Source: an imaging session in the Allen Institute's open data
# A motor cortex neuron that earned water with short bursts and stalled the task with long ones

For twenty minutes, one neuron in the motor cortex of a mouse controlled a water spout. It won 55 of 81 trials, mostly with bursts about two seconds long. Its strongest activity, however, came after the water had been delivered. Seven times it stayed active for so long that the next trial could not begin, once for 25 seconds. The cell had produced similar long episodes while the mouse sat with nothing to do, and that resting activity would have scored about as well as the mouse did, although a second, shorter baseline scored half as well.

Many neighbouring cells switched on when a trial began and off when water came, and their response to each new trial depended strongly on whether the last had been won. This session offers only weak evidence of a neuron being trained. It shows a circuit moving between waiting, working and drinking, with the rewarded cell behaving differently in each state.

## The circuit and the experiment

The cells lay 125 micrometres deep in primary motor cortex, at the top of layer 2/3. Excitatory neurons here combine sensory and frontal input and drive the deeper cells that send commands out of the cortex. In this six-month-old male they made the calcium indicator GCaMP6s, which brightens when a cell fires. A two-photon microscope read 25 hand-picked regions about 19 times a second. Two regions shared their signal and their noise, leaving 24 distinct cells. Activity is given as percent brightness above a cell's baseline, and differences as percentage points.

Each trial began with the spout withdrawing and a tone sounding. Whenever the chosen cell, the "conditioned neuron", was more than about 45% above baseline, the spout stepped closer. Nine steps within ten seconds, about 6 millimetres, allowed the mouse to lick for water. The next trial waited until the cell was quiet. The threshold stayed fixed. In published work on this task, mice improve within tens of trials, and the conditioned neuron gains more activity than most of its neighbours (Daie and colleagues, 2026, preprint).

This session had an extra ingredient. After every trial, won or lost, a pulse of blue light lasting typically 2.3 seconds was delivered, during which the microscope was blind. The mouse had received a virus that the records do not name, so the light's intended action is unknown. Two recordings preceded the task, both listed as stimulus-free: three and a half minutes of rest, and two minutes with the same kind of blind intervals, which I take to be light pulses alone.

## The conditioned neuron was most active when it could earn nothing

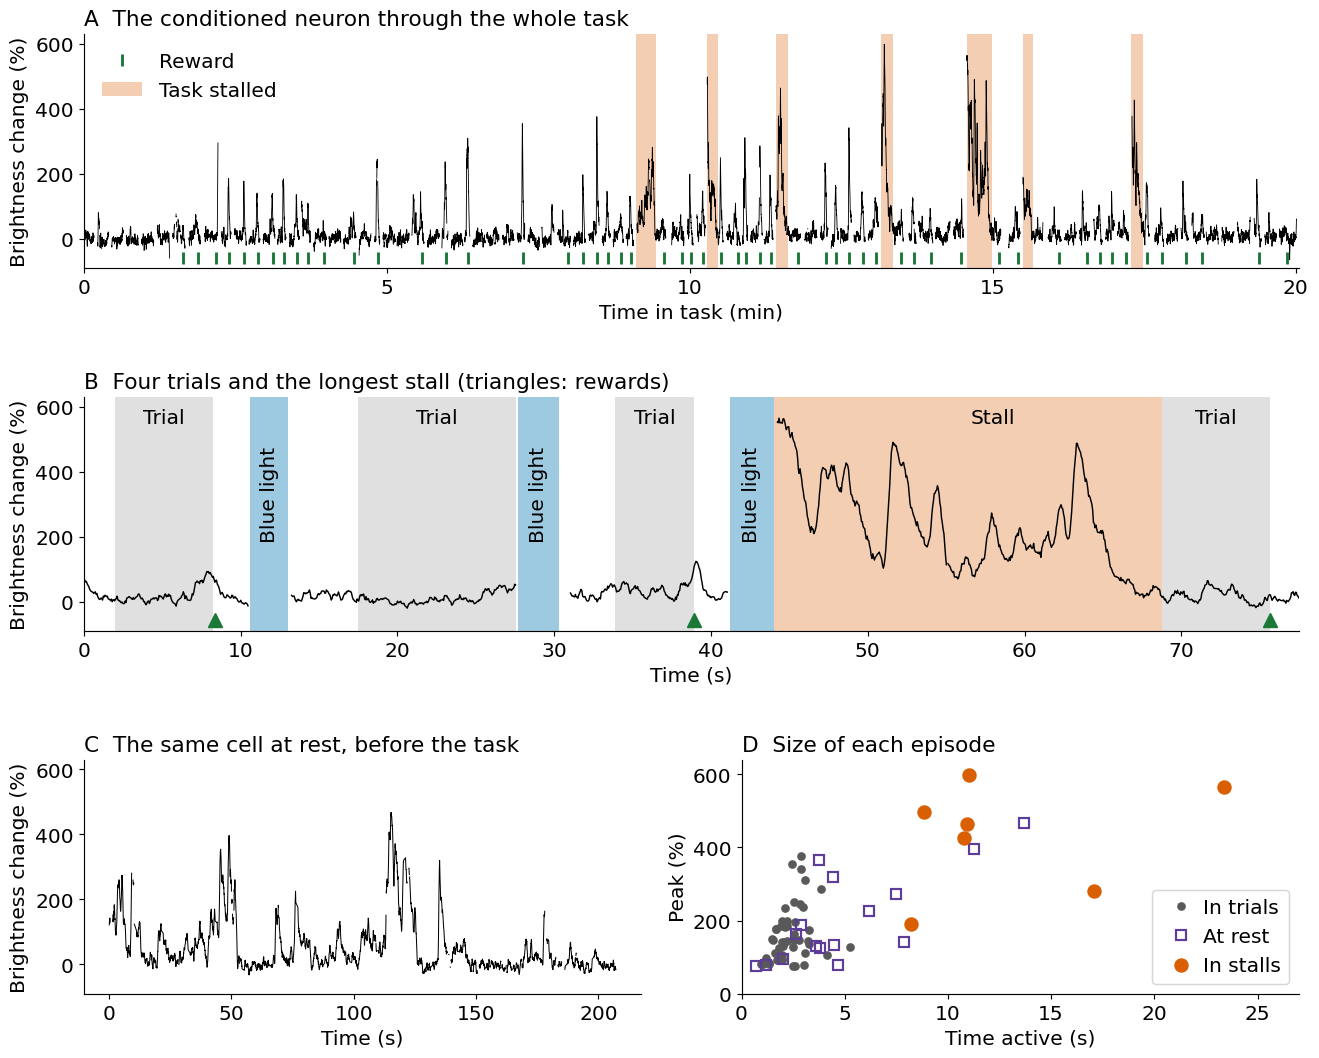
During trials the cell produced 51 bursts, counting rises of at least 75%. The typical burst peaked at 141% and lasted 2.1 seconds, and none lasted more than 5.3. Around a reward, average activity peaked half a second before the water and was back near baseline 1.5 seconds after it.

The seven long episodes were on another scale. Their median peak was 464%, and they stretched the wait between light and tone from the usual 2.2 seconds to between 10 and 25. These stalls filled 10% of the usable task recording but held 60% of the time the cell spent above double its baseline brightness. Trials filled 60% of the recording and held only 25% of that time.

The stalls were not the tails of winning bursts. Each time, the cell had subsided before the light came on. In five cases it was already strongly active when imaging resumed, so it must have started again about two to six seconds after the reward. Stalls also arrived late: none followed the first 22 rewards, and seven followed the next 32. None followed a miss, but only nine misses fell in that later period, so this could easily be chance (p = 0.3).

The published study also found that pauses lengthen with training, by about a second, because the conditioned neuron stays active after reward. Here the delay came from occasional, separate and much longer episodes. Rewards may have made the cell easier to excite, or a less thirsty mouse may have begun to relax after drinking. The light is a third suspect, since every stall began during or just after a pulse.

## The cell had long episodes at rest too

At rest the cell averaged 58% above baseline, allowing for a 10% brighter image, against 21% during trials. Because a burst usually ends a trial, burst counts are the fairer comparison, and they were similar: 4.6 per minute at rest and 5.3 in trials. What differed was duration. Resting bursts typically lasted 4.1 seconds, twice as long as those in trials, and the longest ran for 14, with several peaks in succession.

Success itself may cut the trial bursts short. Of the 51, 35 were still running when water came, and they ended about 0.9 seconds later. The other 16 were mostly small. Resting bursts, cut off in the same way once they would have brought in the spout, would typically have lasted only 2.7 seconds.

The neighbours only partly link the stalls to rest. Relative to ordinary pauses, those that rose in stalls tended to be those that rose with the cell at rest, with a correlation of 0.5 across the 23. Relative to the task as a whole the match was 0.3, within reach of chance and no better than for trial bursts. One of the cell's closest partners at rest stayed silent through five of the seven stalls. Nor did the body mark stalls out. The brain sat about 2 micrometres to one side during trials compared with rest, probably because posture changed. It was at the resting position for 64% of rest and 11% of trial time, but stalls, at 43%, resembled ordinary pauses, at 37%.

Such small shifts are unlikely to create a fivefold brightening, and brain position explained only 8% of this cell's variance. My guess is that the cell sometimes receives sustained drive when the animal is idle and is shut off, perhaps by local inhibition, as the spout arrives and licking starts. There is a precedent in deeper motor cortex, where some neurons fire less during movement, in that case because their membrane potential fluctuates less (Schiemann and colleagues, 2015).

## Resting activity would have won about as often as the mouse did

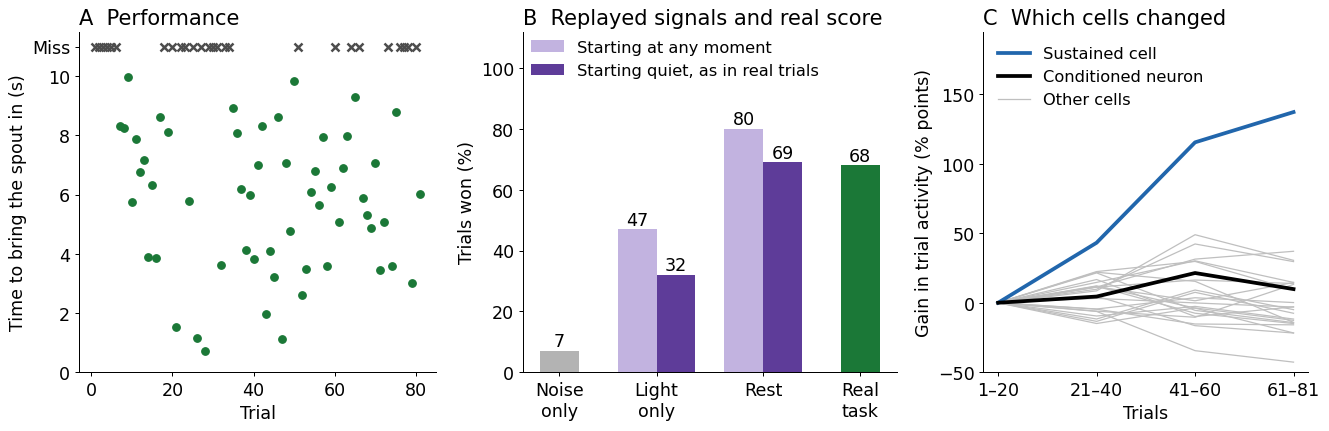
The mouse lost its first six trials and won the next eleven. Across four successive blocks of about twenty trials it won 60%, 55%, 90% and 67%. After the opening failures there was no overall upward trend.

The bursts did matter. One began in 46 of the 55 wins and in only 3 of the 26 misses. But the cell was dim, and measurement noise carried it over threshold in one of every ten quiet frames. Noise alone could move the spout about six of the nine steps, which is also how far it travelled on an average miss. The neuron usually had only to finish the job.

Replaying recorded signals through the spout's rule, which reproduces the real travel to within about one step per trial, shows what the score is worth. Noise alone would have won about 7% of trials. Activity from rest would have won 80%, or 69% if the cell had to be quiet at the start, as in real trials. The mouse won 68%. But the light-only period, recorded just before the task, would have won only 47%, or 32% from a quiet start.

These baselines are short and disagree, and conditioned neurons are normally chosen for being active, which favours the resting figure. The best stretch, 27 wins in 29 trials, may reflect real control: the cell burst about eight times a minute then, twice its rate in the other trials. Yet its quiet level was also slightly higher, enough for noise alone to win about 21% of trials, against 3% at the outset. Ordinary bursts, helped by a drifting baseline, could have supplied most of the water, but modest learning cannot be excluded.

## The largest change was in a cell that controlled nothing

The conditioned neuron's average trial activity rose from 13% in the first block to 33% in the third, then fell to 22%. Its baseline brightened by 11% between the first and third blocks, against 3% for the typical neighbour, so some of this gain may be optical drift. The gain ranked seventh among the 24 cells.

The largest belonged to a cell that climbed slowly after the tone and stayed active for most of the trial. This "sustained cell" tripled its trial activity, from 70% to 208%, while its baseline moved by about 10%. It had already reached about 400% at rest and on the first two trials. What changed most was how often it joined in: it averaged over 100% in 5 of the first 20 trials and 16 of the last 21. Two cells that tended to be active with it roughly quadrupled their activity by the third block. The median neighbour changed by one point, so the field was not simply getting brighter.

The sustained cell's activity did not bring water. Two to four seconds into a trial it averaged 161% on eventual wins and 166% on misses. One of its two partners was modestly more active on wins. Even together, the 23 neighbours predicted only 2% of the conditioned neuron's fluctuations in trial periods held out for testing.

My guess is that the sustained cell reflects a posture or effort that the mouse increasingly adopted while waiting. When the spout creeps forward on noise and bursts come unbidden, almost any habit will often be followed by water and may be reinforced. This differs from the published average, although individual sessions vary widely there too, and a hand-picked set of 24 cells may overrepresent striking ones.

## Trial onset and water switch the circuit between groups of cells

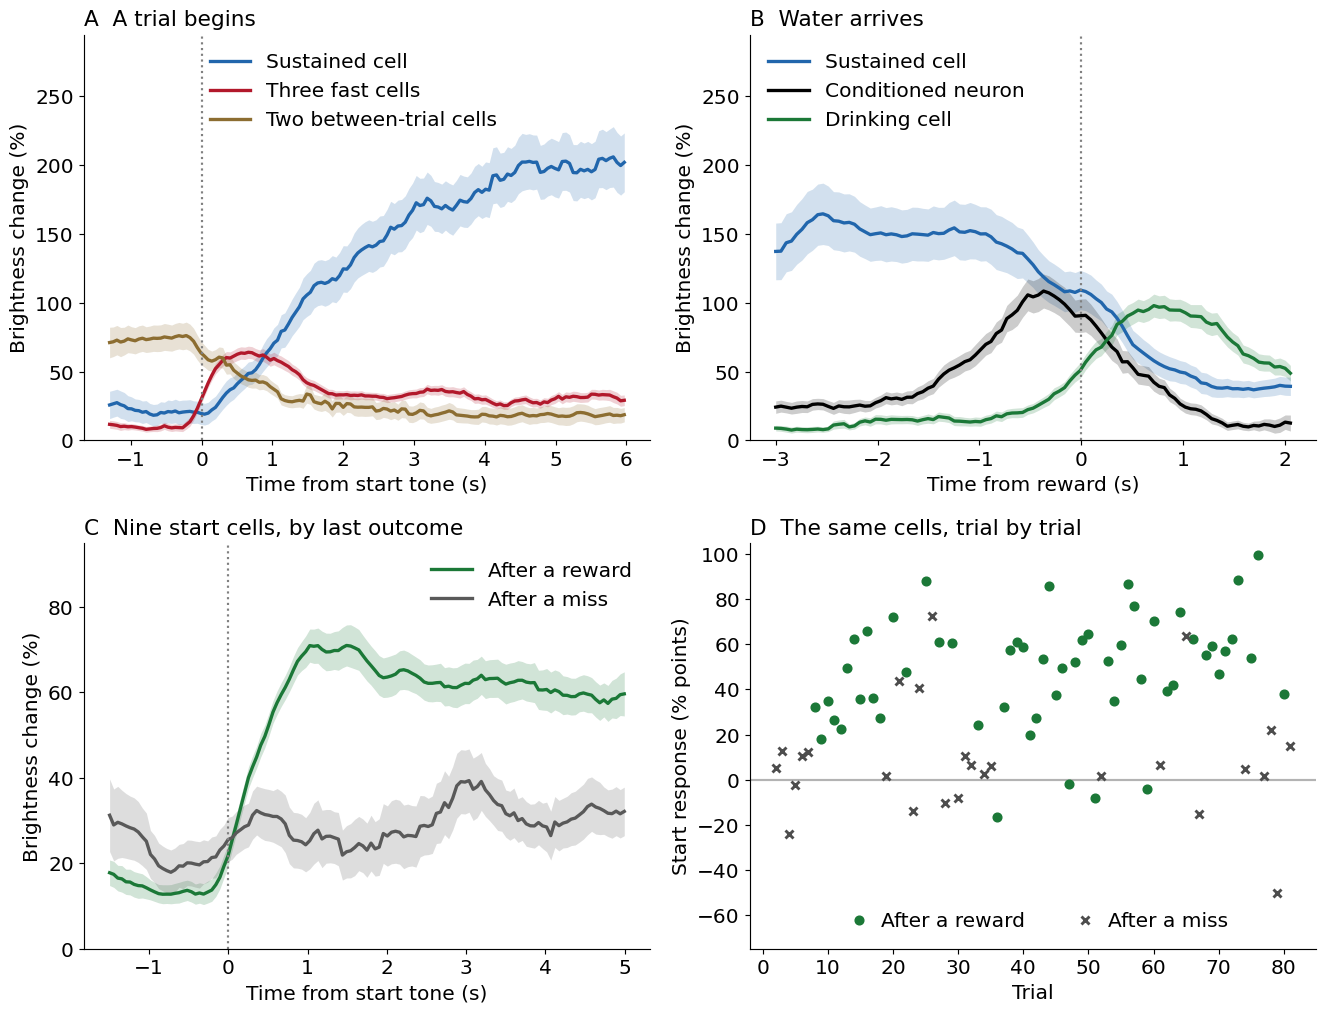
At the start of a trial, 16 of the 24 cells brightened reliably and two dimmed. Changes of about ten points could come from surrounding tissue, but nine "start cells" rose by more than twenty. The three fastest reached half their peak within 0.3 seconds of the tone, whereas the sustained cell took 1.4 seconds. The two cells that dimmed had been active between trials. The conditioned neuron rose by only 15 points, as expected since such cells are normally chosen for a weak start response, and its bursts typically came about four seconds later.

The fastest responses were already under way when the tone sounded. The spout begins withdrawing 0.18 seconds earlier, so its movement is the likely trigger. The noise in the interface allows a test, because it moved the spout while the conditioned neuron was quiet. After about 150 such isolated steps, the same three fast cells brightened by 7 to 12 points, more than at matched moments in other trials, while the typical neighbour did not change. The circuit therefore appears to receive news of single steps, perhaps through touch, sound or a small reflex movement.

Water reversed the pattern. While the mouse licked at about seven times a second, 17 cells dimmed, nine of them, including the conditioned neuron, by more than twenty points. The sustained cell lost about 100 points. Eight of the nine also fell relative to unfinished trials of the same age, so elapsed time is not the explanation. Only one cell rose strongly, by 55 points, and it began before the water, as licking often did. These cells seem more concerned with waiting and working for the spout than with drinking from it. Just one cell, despite clear activity of its own, showed no reliable relation to trial onset, reward or outcome.

## The circuit answers a new trial mainly after a win

The tone was the same on every trial, but the nine start cells rose by 48 points after a rewarded trial and only 8 after a miss (panels C and D above). The difference held throughout the session and exceeded every comparison with the outcomes shifted in time. It was not merely a lower starting level, since the cells reached 61% after rewards and 29% after misses. The conditioned neuron did not share this preference.

The last outcome was evident even before the tone, which came about seven seconds after a reward and five after a miss. Three cells were then two to four times as active after a reward, while the sustained cell showed the reverse. The neighbours identified the previous outcome with 87% accuracy on held-out trials, where chance is 50%. They predicted the coming outcome at only 55%.

Motor cortex is known to carry the result of one attempt into the next (Levy and colleagues, 2020). Here, much of that trace may be held by the body. Brain position alone identified the last outcome at 69%, and removing everything related to position reduced the cells' accuracy to 64%, although the cells still separated outcomes well among trials with similar focal depth. At trial onset the brain shifted about 2 micrometres after a win and 0.4 after a miss. The spout also withdraws from closer to the mouth after a win. But near misses, with seven or eight of the nine steps made, gave a start response of only 17 points.

Probably, drinking puts the mouse and its cortex into a distinct state, from which the departing spout provokes a vigorous return to work. After a miss there is no such state to leave. The large response brought no clear advantage: 74% of trials after a reward were won, against 58% after a miss, a gap compatible with chance.

## Two cells answered the light, mostly before the task began

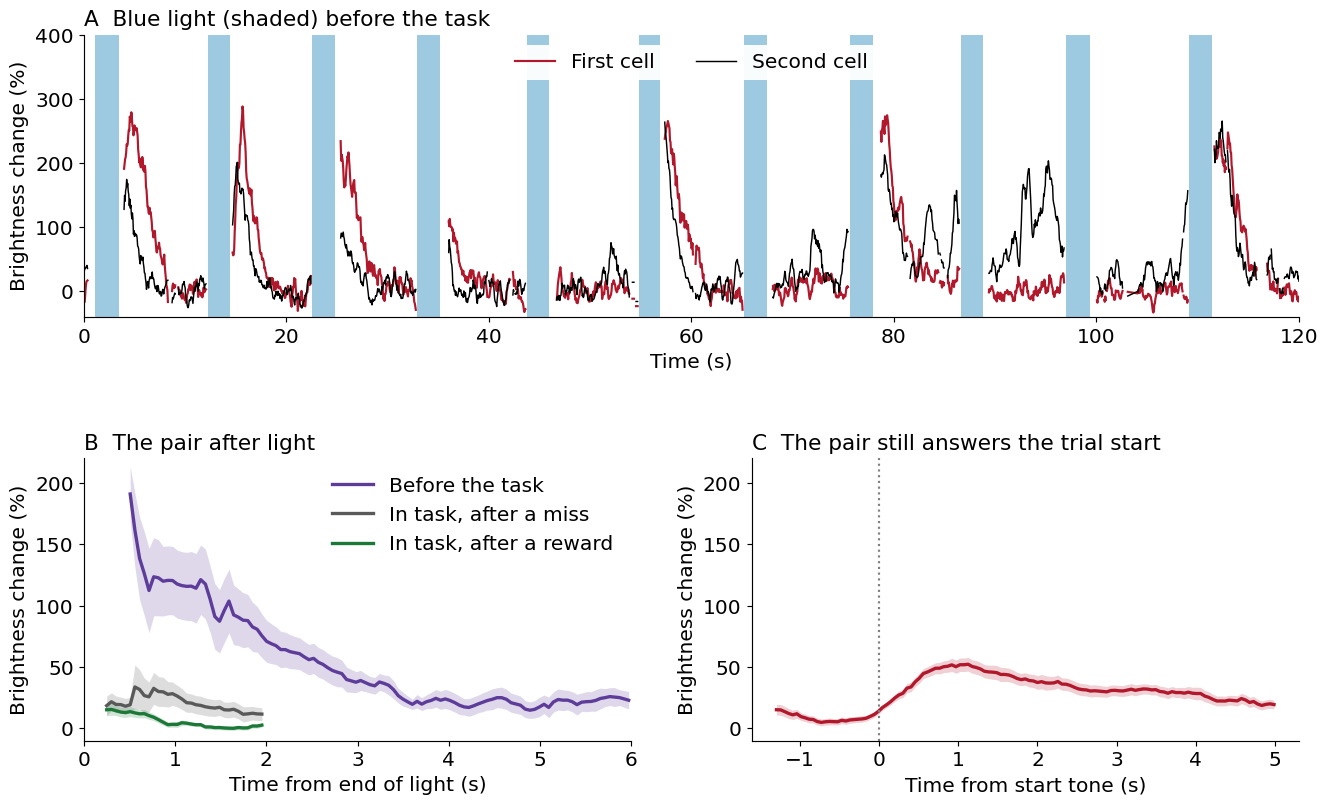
In the light-only period, one cell was strongly active after 7 of 11 pulses, averaging 123% over all pulses. A second cell succeeded and failed largely on the same pulses, with a correlation of 0.87. They appear to be separate cells, since their frame-to-frame noise was independent.

During the task, the first cell responded after only 5 of 80 pulses and the second after 4. Drinking does not account for the loss, because the first cell responded after just 4 of the 26 pulses that followed misses. Nor had the pair gone silent, as both were start cells.

Direct excitation by light should be more dependable than this. Shared successes and failures suggest a common input, such as a startle or orienting movement that fades once the flash is familiar and the mouse is occupied. If the light excited the conditioned neuron, it did so rarely: apart from the seven stalls, the cell averaged 9% after a pulse.

A slower action remains possible. Each pulse lasted about a fifth as long as the unlit part of the preceding trial cycle. A similar proportion of blue light has been used to drive a light-sensitive blocker of CaMKII, an enzyme needed for synaptic strengthening (Widmer and colleagues, 2022). If this mouse carried such a tool, weak learning might have been the intended result. That is speculation: nothing here identifies the virus, and no trial went without light.

## What this session can support

These are measurements from one mouse on one day, with an unknown training history. The signals include some light from surrounding tissue, and neither cell positions, pupil size nor body movements were available. Every statement about posture or arousal rests on licks and on brain position sampled about once a second.

Within those limits, the rewarded neuron earned water with brief bursts and delayed it with long episodes. Its neighbours tracked the stage of the trial and the last outcome while revealing almost nothing about when it would burst. A respectable score in a single-neuron interface can arise with little sign that the circuit has singled out that neuron.

